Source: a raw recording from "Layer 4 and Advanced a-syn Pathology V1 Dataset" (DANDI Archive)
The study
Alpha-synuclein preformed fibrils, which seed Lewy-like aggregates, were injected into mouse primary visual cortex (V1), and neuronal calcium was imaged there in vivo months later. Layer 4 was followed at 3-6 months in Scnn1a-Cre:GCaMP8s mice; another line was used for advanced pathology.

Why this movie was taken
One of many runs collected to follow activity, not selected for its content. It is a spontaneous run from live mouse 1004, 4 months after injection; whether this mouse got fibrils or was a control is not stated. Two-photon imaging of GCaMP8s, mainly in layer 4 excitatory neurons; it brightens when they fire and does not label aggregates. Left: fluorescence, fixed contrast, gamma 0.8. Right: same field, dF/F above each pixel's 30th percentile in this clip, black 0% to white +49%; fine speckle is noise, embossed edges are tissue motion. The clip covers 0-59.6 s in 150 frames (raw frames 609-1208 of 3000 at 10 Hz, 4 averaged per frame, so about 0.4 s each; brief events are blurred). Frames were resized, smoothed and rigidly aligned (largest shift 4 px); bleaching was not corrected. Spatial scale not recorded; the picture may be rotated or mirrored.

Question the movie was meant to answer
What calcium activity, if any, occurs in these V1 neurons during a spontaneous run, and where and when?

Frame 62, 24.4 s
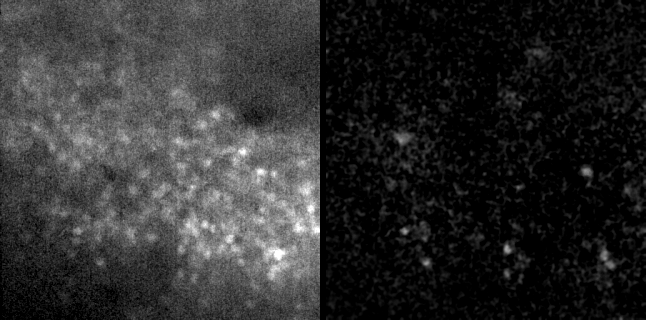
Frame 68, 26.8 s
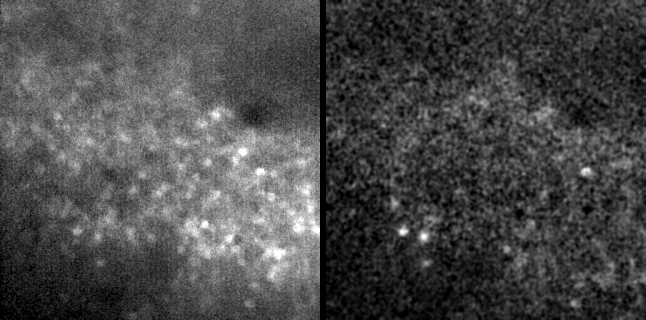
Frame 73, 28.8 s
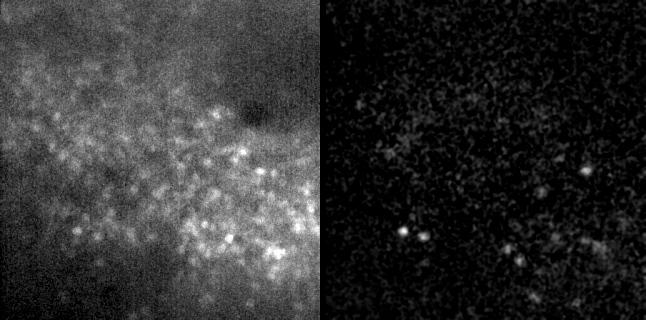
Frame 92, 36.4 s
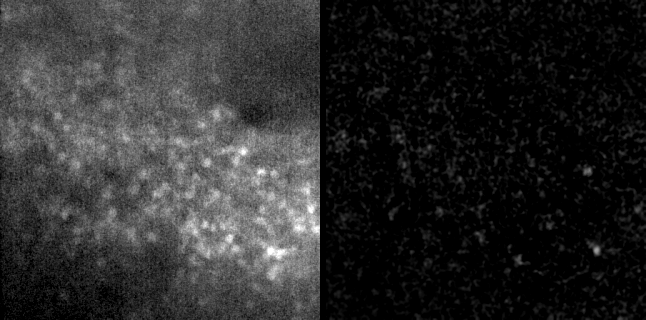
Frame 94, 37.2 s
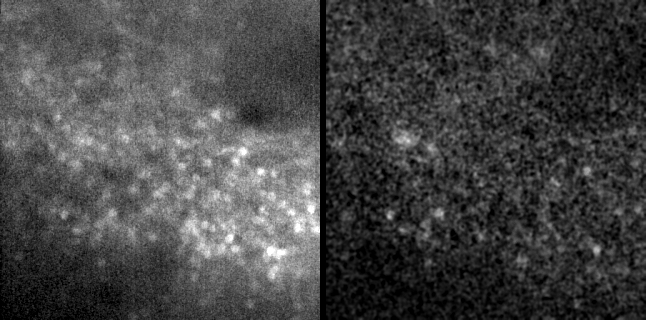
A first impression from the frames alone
One neuron seems to switch from silence to persistent activity at about 22-24 s and stays engaged, with one lapse, to the end. Seen: the sheets show no clear dF/F at this position before about 22 s. The same position is then raised at 23.6-28.8, 30.4-38.8, 40.0-40.8, 50.8-52.4 and 54.4-58.4 s, and faintly at 36.4 and 59.6 s. It nearly disappears around 44-49 s. The notes treat these as several appearances of a deep or vessel-side dense-half cell, but the position matches throughout, so they look like one cell. Inference: most other cells here are active for a few seconds, so this is an outlier, possibly from a change in excitability or sustained input. Hyperactive cells are relevant to an alpha-synuclein study, but treatment is unknown. Slow depth drift bringing the soma into focus is the main alternative, because it also becomes clearer in raw fluorescence.

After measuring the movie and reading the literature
One neuron steps up and stays bright
In a one-minute recording from mouse visual cortex, one nerve cell brightens in several steps between about 10 and 24 seconds and stays bright with dips to the end; this is probably a long but ordinary bout of activity, focus drift may have shaped part of it, and nothing links it to disease.

One layer 4 soma of 189 in this clip of mouse visual cortex becomes and stays bright. Depth was not measured, behaviour and treatment are not stored, and only 60 s of a 300 s run were available, so cause and persistence beyond the clip are untested.

What is seen is solid. Five of five difference images from separate times show the same soma. It rises 3.8-fold after neuropil subtraction, the largest early-to-late step measured. It was not a sudden switch: the climb begins near 10 s, with steps at about 15, 19 and 22-24 s. The dF/F panel hides the early part because its zero is each pixel's 30th percentile within this excerpt. That processing created the apparent silence, but not the brightening, which is in the fluorescence panel. Averaging four frames blurs events and could merge separate bursts into a plateau; the excerpt may cut a longer or shorter episode.

The main rival is focus drift, and some measurements favour it. Slow components of 36 static cells account for 68% of the trace, beyond chance (p 0.013) and more than for any of 36 other active cells. Tissue was displaced by 1-3 px at about 40-50 s, overlapping the lapse. A neighbour dims as this cell rises, although that followed a transient. Against drift as the main cause, the five largest one-frame rises each rank first of 189 while static cells change by -1% to +5%, and after high-pass filtering the static components explain 9%. Eighteen of 23 bright cells within 70 px changed by under 25%. The soma stays bright in 7 of 7 displaced frames 100-106 and is still low at frames 126-127, when displacement has nearly gone. Rise-fall asymmetry is only weak support. I therefore think activity is the main source, with a possible focus contribution to the slow ramp or lapse.

Is the cell unusual? Its 26.8 s run is the longest of 389 active somata in six clips, but the next are 22.8, 22.4 and 22.0 s, and five of five other movies contain runs of 15 s or more. Its fraction of time active ranks second and its step fifth. This looks like the tail of a distribution. The nearest paper opened describes sustained post-fidget activity in visual cortex, including Scnn1a mice (PMC9512619); raised spontaneous activity after fibril seeding is a group result in somatosensory cortex (PMC8643497). Only a longer single example remains as new. No paper for this dataset was found, and nothing here supports a synuclein link.

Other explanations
1. Axial drift as the main cause: about 12%; as a partial contributor to the 10-20 s ramp or the 42-50 s lapse, about 30%. For: a check R2 test, a check displacement during the lapse, slow loss of similarity to the early image, first inactive-pixel component r -0.66 with the trace, neighbour (181,257) dims as this cell rises (r -0.64 over 80 frames). Against: one-frame rises with static neighbours, 9% high-pass R2, and that neighbour returning roughly to its starting level after a 5-9 s transient.
2. Field-wide brightness: about 1%. Steps at 15, 19 and 21.6 s fall on field rises; frame 38 has a field rise of 11.7%, but frames 59 and 128 have +0.6% and -1.4%.
3. Different cells at different times: about 3%; 5 of 5 footprints agree.
4. Display baseline: explains the apparent silence until 22 s, not the rise.
5. Lasting excitability change, pathological or not: about 6%. One cell, 36 s, treatment unknown, no aggregate label.

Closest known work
NEAREST OPENED: PMC9512619 (passages opened). Same: includes Scnn1a layer 4 visual cortex neurons; an 'Active' class keeps raised activity through the post-fidget period. Differs: event-aligned averages with behaviour recorded, no fibril study. Left as new: only one longer example, in one cell, without behaviour.
PMC8643497 (passages opened). Same: awake 10 Hz imaging after fibril seeding, raised spontaneous transient frequency and amplitude. Differs: striatal injection, layer 2/3 somatosensory cortex, 9 months, controls known, transient kinetics unaltered; no persistent single-cell switch in the passages read.
PMC5030095 (passages opened): locomotion modulates layer 4 V1 excitatory neurons; no single-cell plateau in passages read.
PMC7318612 (passages opened): somata change little with a few microns of z-motion, boutons much more; this is a general statement, not a test here.
PMC11289260 and PMC12415221 (abstract openings only): sustained response modes in locomotion; hyperactive and silent cells in amyloid mice.

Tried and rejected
Simple 9-16 px annulus: contaminated by neighbours, made (181,257) look like a mirror-image step (-52, r -0.77); repeated with a ring excluding all somata. Residual lateral motion after registration: under 0.6 px, r 0.23 and -0.04. Applied displacement: r -0.35 and -0.31 with the trace; in displaced frames the soma averages 182 versus 214, and nearby cells mostly 0.7-1.2 of their level, so a modest motion effect on the lapse is possible. Rise/fall asymmetry as proof of calcium: dropped to weak support. Same cell in other clips: no match. Uniqueness: fraction-on ranks second (0.61 versus 0.67) and absolute step ranks fifth among pooled ROIs; only run length ranks first, of 389 active cells. Raw 10 Hz data over 3000 frames: not available.

